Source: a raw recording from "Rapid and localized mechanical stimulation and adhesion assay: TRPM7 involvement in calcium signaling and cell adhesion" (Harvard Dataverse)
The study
The authors built a device that vibrates a soft gel beside a cell and tested how substrate adhesion, and separately knockdown of the ion channel TRPM7, bear on calcium signalling in human umbilical vein endothelial cells (HUVECs).

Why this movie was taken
It is one of many recordings in a series comparing gel coatings. This 20 kPa polyacrylamide gel had 5% of the normal fibronectin and no crosslinker; no siRNA. Left: DIC. Right: same field, YPet/ECFP ratio of the Cameleon calcium sensor (higher = more calcium): blue <=1.5, cyan 2.0, green 2.7, yellow 3.7, red >=5. Brightness follows sensor fluorescence; colour in dim areas is unreliable, and YPet saturation lowers the ratio in the brightest pixels. Widefield, 40x, 37 C; about 0.4 µm per pixel (inferred). There are 23 unevenly spaced frames over 501 s: frames 1-5 every 30 s (0-120 s), then a pause; frame 6 is at 238 s, then about 5-16 s steps, and 30 s steps from 351 s. In the pause a glass probe was set about 6 µm from a cell edge, briefly vibrated (about 207 Hz) and lifted. The vibration is not filmed, and probe position and exact stimulus time are not given. No bleach or drift correction.

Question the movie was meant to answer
Does the calcium ratio differ before and after the stimulus on this coating, and if so where, when and for how long?

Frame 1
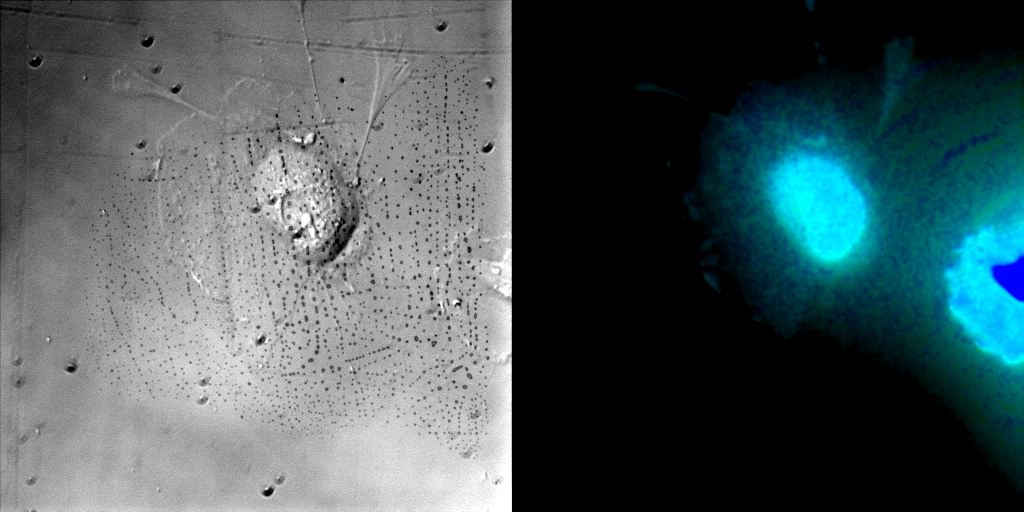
Two human umbilical vein endothelial cells sit on a soft gel that offers little fibronectin, none of it crosslinked in place: one whole cell, and a neighbour cut off by the edge of the field. Endothelial cells normally grip matrix through integrins coupled to actin, so deforming the substrate can pull on the cytoskeleton and membrane. In other endothelial work, such pulling opens calcium-permeable channels and can trigger release from the endoplasmic reticulum. Cameleon reports the result: calcium-bound calmodulin folds the sensor, bringing ECFP and YPet together and raising the ratio. The experiment asks whether a brief vibration of the gel beside a cell can still raise calcium when its anchorage is this sparse.

At this first baseline point the whole cell appears to be at rest, its thick central body holding a fairly even ratio near 2 with no local hot spot or wave. The cell keeps a tall, rounded centre, with a faint thin lamella to one side and slender processes ending in fan-shaped tips. That form suggests incomplete spreading, probably from weak adhesion, though one cell cannot show the cause. The neighbour's body has a similar ratio; the very low patch inside it is probably YPet saturation rather than low calcium, and the dim haze between the cells cannot be read reliably.

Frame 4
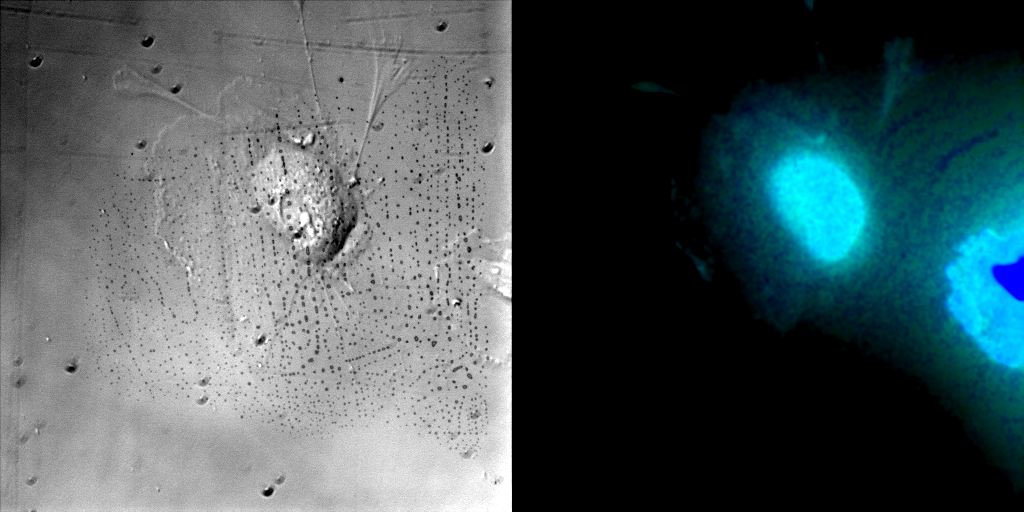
The endothelial cells remain at calcium rest through this pre-stimulus stretch, with no spike, hot spot or travelling wave. By the recording schedule this fourth baseline point is nearer 90 s than the labelled 68 s. The whole cell's ratio stays close to 2 across its body. It slips only slightly from the first frame, and the neighbour's falls a little more, mostly by the second frame. Because both cells drift the same way, uncorrected YPet bleaching is a likely cause, though a small shared fall in resting calcium is possible. Any later rise must be judged against this slowly falling baseline.

Quiet calcium does not mean an idle cell. The edge of its thin lamella ruffles and reshapes on the side away from the neighbour, and a small flap becomes clearer at the body's lower flank. Actin assembly probably drives this probing, while the body and fan-tipped processes stay in place, so the sparse anchorage is holding.

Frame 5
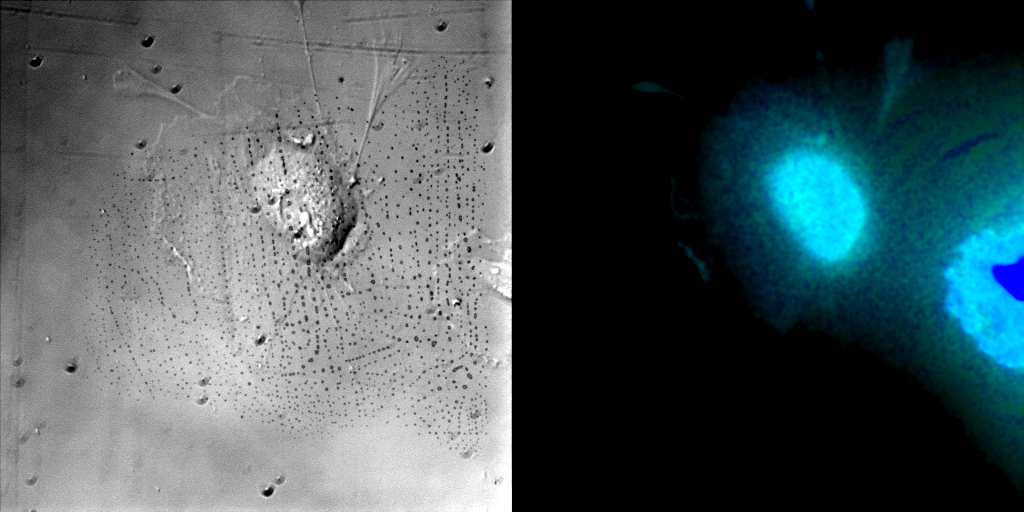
The endothelial cells end the baseline still at calcium rest: this is the last point before the stimulus, about 120 s by the recording schedule rather than the labelled 91 s. The whole cell's ratio is slightly lower again but still near 2 and even across its body. The neighbour changes little, with no focal rise or wave. The slow slide still fits YPet bleaching better than signalling, although sampling every 30 s could miss a brief transient.

The whole cell's lamella is quiet too, near 1.85, and it keeps remodelling on the side away from the neighbour. Its margin now shows sharper ridges in DIC, and the Cameleon fluorescence there, patchy since the start, lines up with them in thin strips, so cytoplasm has probably gathered in the folds as actin-driven ruffles thickened the edge. The strips are dim, but their ratio stays level. The cell body and fan-tipped processes hold their positions, so this edge activity proceeds without visible detachment or a calcium rise.

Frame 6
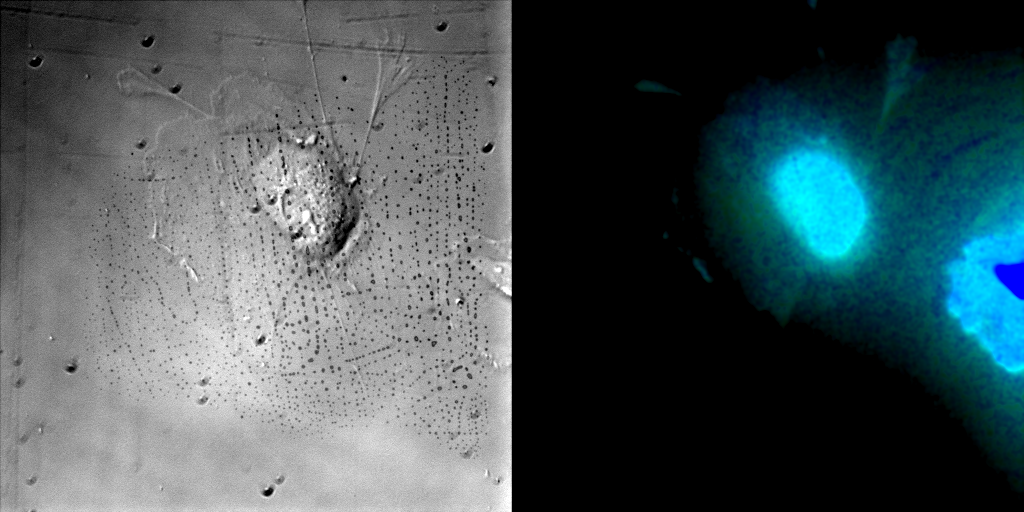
The whole cell now carries a local calcium rise in its thin lamella, in this first point after the stimulus pause, about 238 s by the recording schedule rather than the labelled 114 s. On the side away from the neighbour, the ratio between the body and the lamellar edge has climbed from about 1.85 to 2.1-2.2, over roughly 500 µm², reaching down to the pointed lower margin. The cell body stays near 1.96, the upper lamella near 1.85 and the neighbour at rest. Equally dim areas elsewhere do not change, so low signal alone does not explain the rise.

In HUVECs on fully coated gels, such vibration raises calcium through stretch-activated channels; the rise tends to stay local when store release or actomyosin contraction is inhibited (PMC3203865). Here calcium probably entered through lamella near the probe without triggering large-scale release, though the probe's position is not given and the onset was unfilmed.

The lower lamellar margin has drawn back by about 3-4 µm over the pause, while the body and fan-tipped processes keep their grip.

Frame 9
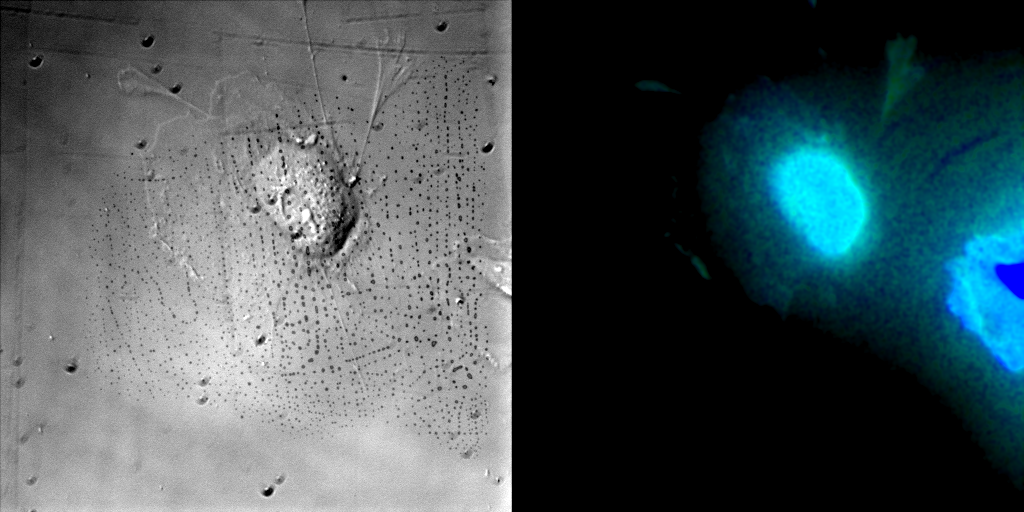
The whole cell's local calcium rise peaks and begins to clear, 5, 13 and 20 s after the previous point by the recording schedule. At 5 s the lamella away from the neighbour is still near 2.1-2.2 and the rise reaches further along the lower margin; it then falls to about 2.0 and 1.93. The Cameleon-filled strips at the far edge rise later, peaking near 2.2 at 13 s. The fan-tipped process on the neighbour's side also rises, first near the body (about 2.2 at 5 s), then in its fan (about 2.15 at 13-20 s). Calcium probably spreads outward along these thin parts or enters there separately.

The thick body stays near 1.96, the other fan-tipped process near 2.0 and the neighbour at rest, so this is not a cell-wide response. Thin rims that change sides on both bodies probably reflect slight misalignment of the YPet and ECFP images; the lamellar rise does not, because it is broad and decays in place.

The lower lamellar margin draws back another 2-3 µm, perhaps as contraction pulls on weak adhesions, while the far ridge softens a little.

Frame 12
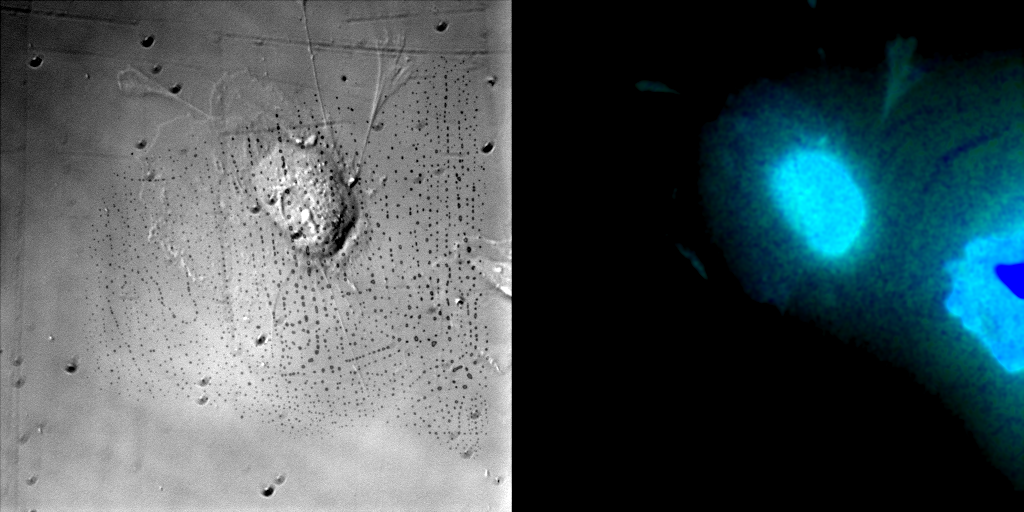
The whole cell clears the last of its local calcium rise in these three points, 28 to 44 s after the first post-stimulus point by the recording schedule. The lamella is back near 1.85-1.9 by the first of them, while the far strips settle to about 1.95. The fan-tipped process on the neighbour's side lags, falling from about 2.1 to 2.0-2.05. The lamella was therefore visibly raised for at least 20 s, and the process for somewhat longer; pumps and exchange with the bulk cytoplasm probably remove the calcium.

The whole cell's body holds a ratio close to 2 throughout, and the neighbour stays level apart from a flank rim that varies between neighbouring points and is probably image misalignment. The rise never became cell-wide.

The lamellar ridge away from the neighbour keeps softening, and its Cameleon-filled strip dims and thins while the cell body stays sharp. The lower margin creeps inward by another micrometre or two. The body and fan-tipped processes keep their positions, so the local response has come and gone without visible detachment.

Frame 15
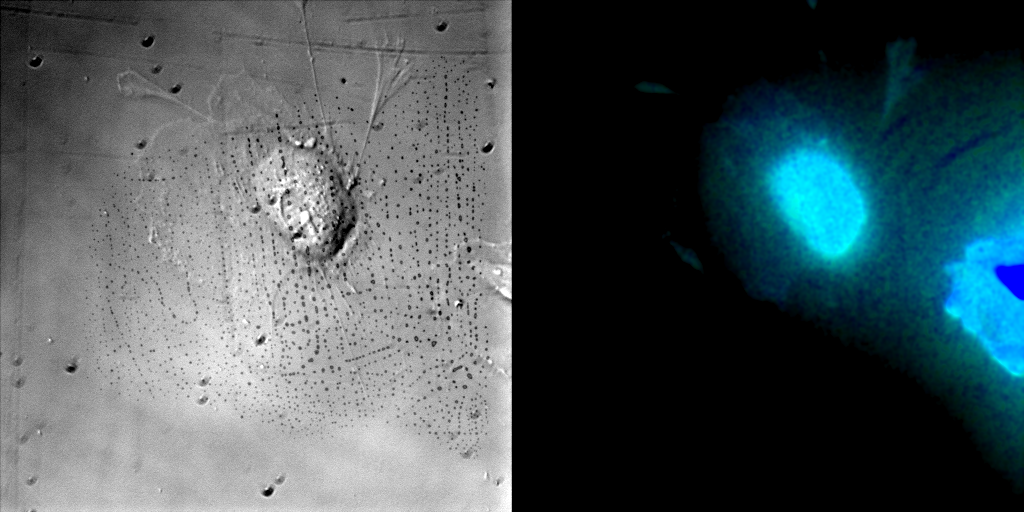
The endothelial cells are back at calcium rest, now roughly 50 to 75 s after the first post-stimulus point by the recording schedule. The whole cell's lamella sits at its pre-stimulus level, near 1.85, and the fan-tipped process that lagged has returned to about 1.95. The body stays near 2; it reads very slightly higher in the last two points, but the step is small and not clearly shared by the neighbour, so measurement variation could explain it. A brighter rim appears on one flank of both cells, vanishes, then weakly favours the opposite flank, which again points to image misalignment rather than membrane calcium entry. No second rise follows the first.

The whole cell's lamella keeps remodelling at resting calcium. Its far ridge flattens further and the Cameleon-filled strip there becomes fainter, probably as a ruffle settles or cytoplasm leaves it. The lower margin now nearly holds its place. The lamella above the body remains visible, and the body and fan-tipped processes hold their places, so adhesion persists.

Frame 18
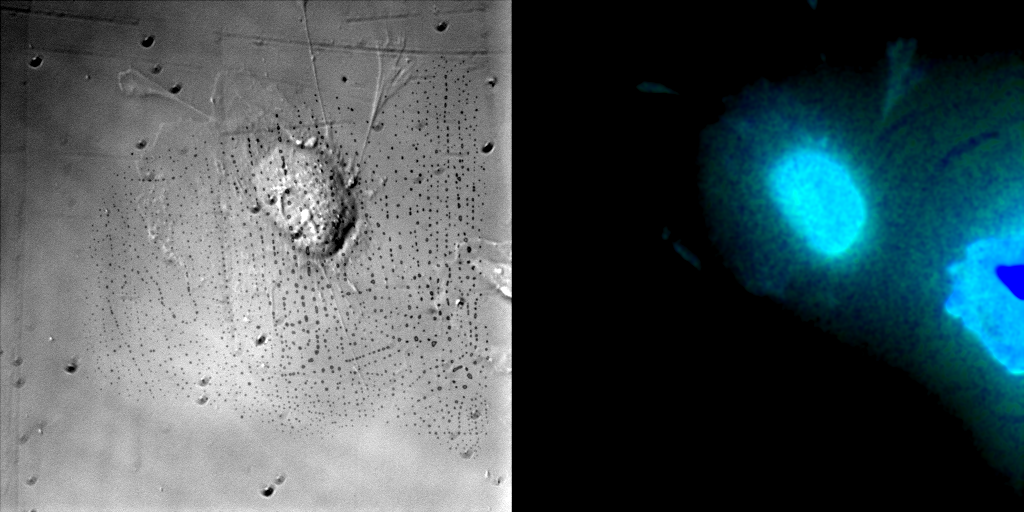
The endothelial cells remain at calcium rest, now about 113 s after the first post-stimulus point by the recording schedule. The whole cell's lamella stays near 1.9 and its body near 2, varying only as much as neighbouring points do. The neighbour also stays level, slightly lower than the whole cell. The slight step noted earlier in the body has not grown, so measurement variation explains it better than a developing signal. The faint rims still come and go without spreading inward. The local rise has therefore ended without a visible relapse or delayed spread.

The whole cell's thin lamella continues to change slowly. Its margin above the body, between the slender processes, looks reshaped and slightly broader, while the far ridge remains subdued, probably through continued actin assembly and ruffle turnover. The lower margin draws inward again, by about 2 µm, and its pointed tip smooths away. The body and fan-tipped processes hold their positions, so the cell gives up lamella locally while staying anchored.

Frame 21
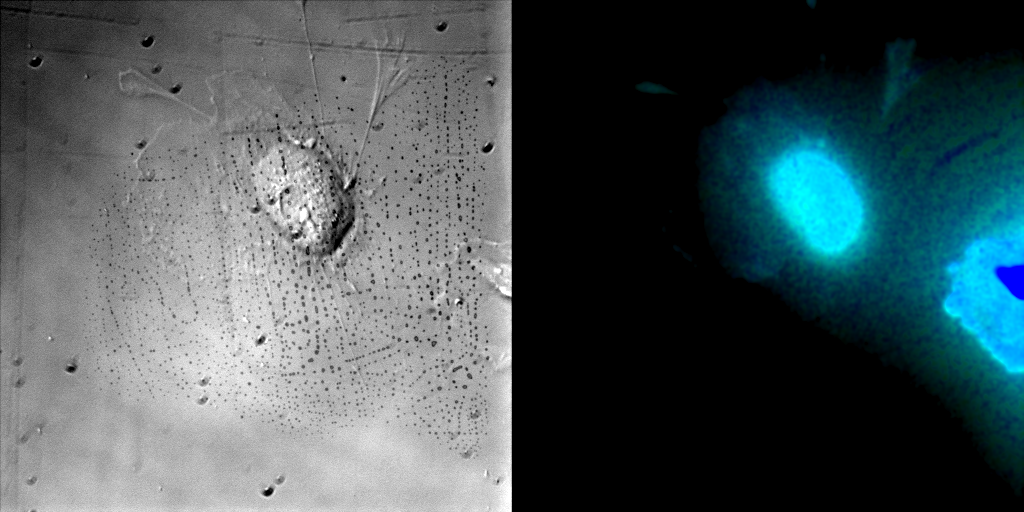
The endothelial cells are still at calcium rest, now about 203 s after the first post-stimulus point by the recording schedule. The whole cell's body reads slightly higher at one point, mostly toward its lower end, then settles back near 2. The neighbour's lower flank brightens at the same time, so image misalignment or measurement variation explains this better than a calcium transient, although the 30 s spacing cannot follow a brief event. The lamella stays near 1.9, and neither cell shows a spreading front or a lasting shift.

The whole cell now clearly retracts the lower part of its lamella. That margin moves in by about 2 to 4 µm over these points, and a new ridge appears beside the lower end of the body in DIC, probably as actomyosin contraction gathers lamella that has lost its grip. Its far ridge flattens further and the Cameleon-filled strip there almost disappears, while the margin nearer the upper process becomes a sharper, continuous line. The cell is giving ground on one side while its body and fan-tipped processes stay put.

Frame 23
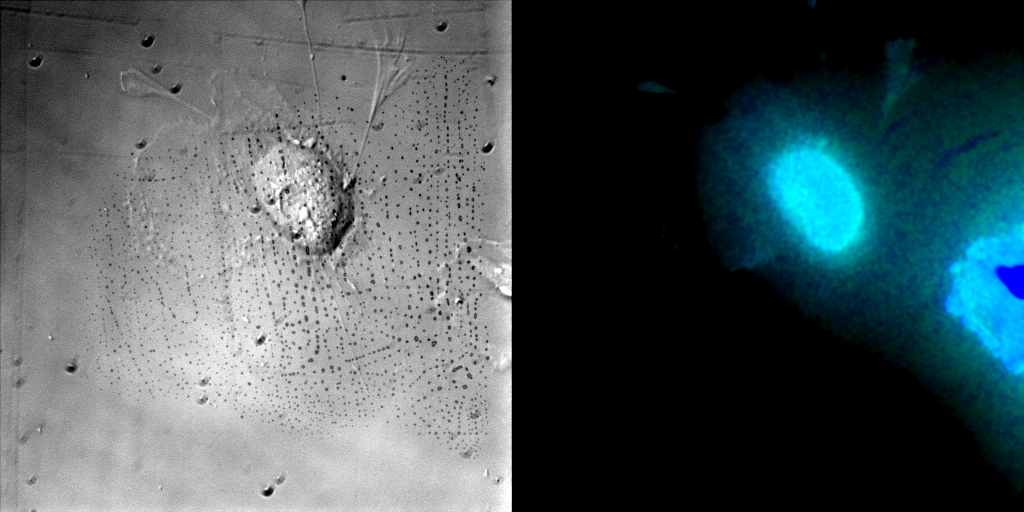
The endothelial cells finish the record at calcium rest, about 263 s after the first post-stimulus point. The whole cell's body stays even near a ratio of 2 and its lamella near 1.87, without a hot spot or front. The neighbour's outer flank loses its higher-ratio rim while its interior barely changes, which fits image misalignment rather than calcium leaving the cytoplasm.

The whole cell keeps pulling in its lower lamella, and the ridge beside its body is now sharper, while its body and fan-tipped processes stay attached. Contraction or folding on weak adhesions probably explains this; a link to the earlier calcium rise is only a guess.

Across the movie, the cell gave a small, local calcium rise in its lamella after the pause, with a slightly later rise in one process, and returned to rest within about half a minute of imaging resuming. The body and the neighbour never joined in. Sparse fibronectin may have limited the force reaching channels or the signal's spread, but weak stimulus delivery or an unusually unresponsive cell would look similar, and a larger early peak could lie in the unfilmed pause.

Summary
Endothelial cells grip matrix through integrins linked to actin. In HUVECs on fully coated gels, vibration raises calcium through stretch-activated channels, then store release (PMC3203865). Cameleon reports it as a higher ratio. Here, on sparse, uncrosslinked fibronectin, one whole cell with a tall body, thin lamella and fan-tipped processes sits near a partly visible neighbour.

By the recording schedule, both cells rest from 0 to 120 s. When imaging resumes at 238 s, after the unfilmed vibration, the lamella away from the neighbour is raised from about 1.85 to 2.1-2.2. It stays high at 243 s, falls by 251-258 s and is at baseline by 266 s. Strips at the far edge and one fan-tipped process peak slightly later and clear by about 282 s. The body, near 1.96, and the neighbour do not respond.

The lamella remodels throughout. Its far ridges fade after the stimulus, and its lower margin retracts by about 16 µm at its most mobile part, mostly after 120 s. The body and slender processes remain attached.

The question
Yes, but locally and briefly. After the stimulus, in frames 6-8 (238-251 s), the whole cell's lamella on the side away from the neighbour is up to about 15% above its frame 1-5 level. The process on the neighbour's side is raised in frames 7-10 (243-266 s), almost settled by frame 11. All is near baseline by frame 12 (282 s). The rise lasts at least 20 s in the lamella; its onset and true peak fall in the unfilmed gap. The body and neighbour show no matching change, so averaging over the cell would hide the response.

The site fits entry near the probe, but the probe's position is unverified. The signal is small and dim; equally dim areas that stay flat argue against an artefact. A fully coated recording made the same day (dish 1, cell 3) shows a far larger, cell-wide rise, as weak adhesion limiting the response would predict. Among three other recordings on this coating, one (23 April, dish 1, cell 7) shows a similar brief local rise and two show no clear one. That cell also had a tip rise before its stimulus, so a spontaneous local event cannot be excluded here. These few cells cannot settle cause.

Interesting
1. The lamellar response comes first, then the far strips and one process, while the thick body between them stays flat. Calcium may spread through thin regions, or enter at several sites and be diluted in the body. Confidence is high for the local rise, low for its route. Faster imaging through the stimulus, with gadolinium or thapsigargin, would separate entry from release.

2. The lower lamellar margin hardly moves from 0 to 120 s, draws back 3-4 µm across the pause and 2-3 µm in the next 20 s, and retracts again after 351 s, when a ridge forms beside the body. Local calcium could promote myosin contraction on weak adhesions, but the retraction outlasts the signal and could be unrelated. Confidence is high for retraction, low for the link. A myosin inhibitor and unstimulated controls would test it.

3. The upper far margin seems to shift outward as the lower margin retracts, while the fan-tipped processes stay put. The cell may be redirecting protrusion around longer-lived adhesions. Confidence is moderate. LifeAct and paxillin imaging would show whether actin assembly and adhesions follow this pattern.

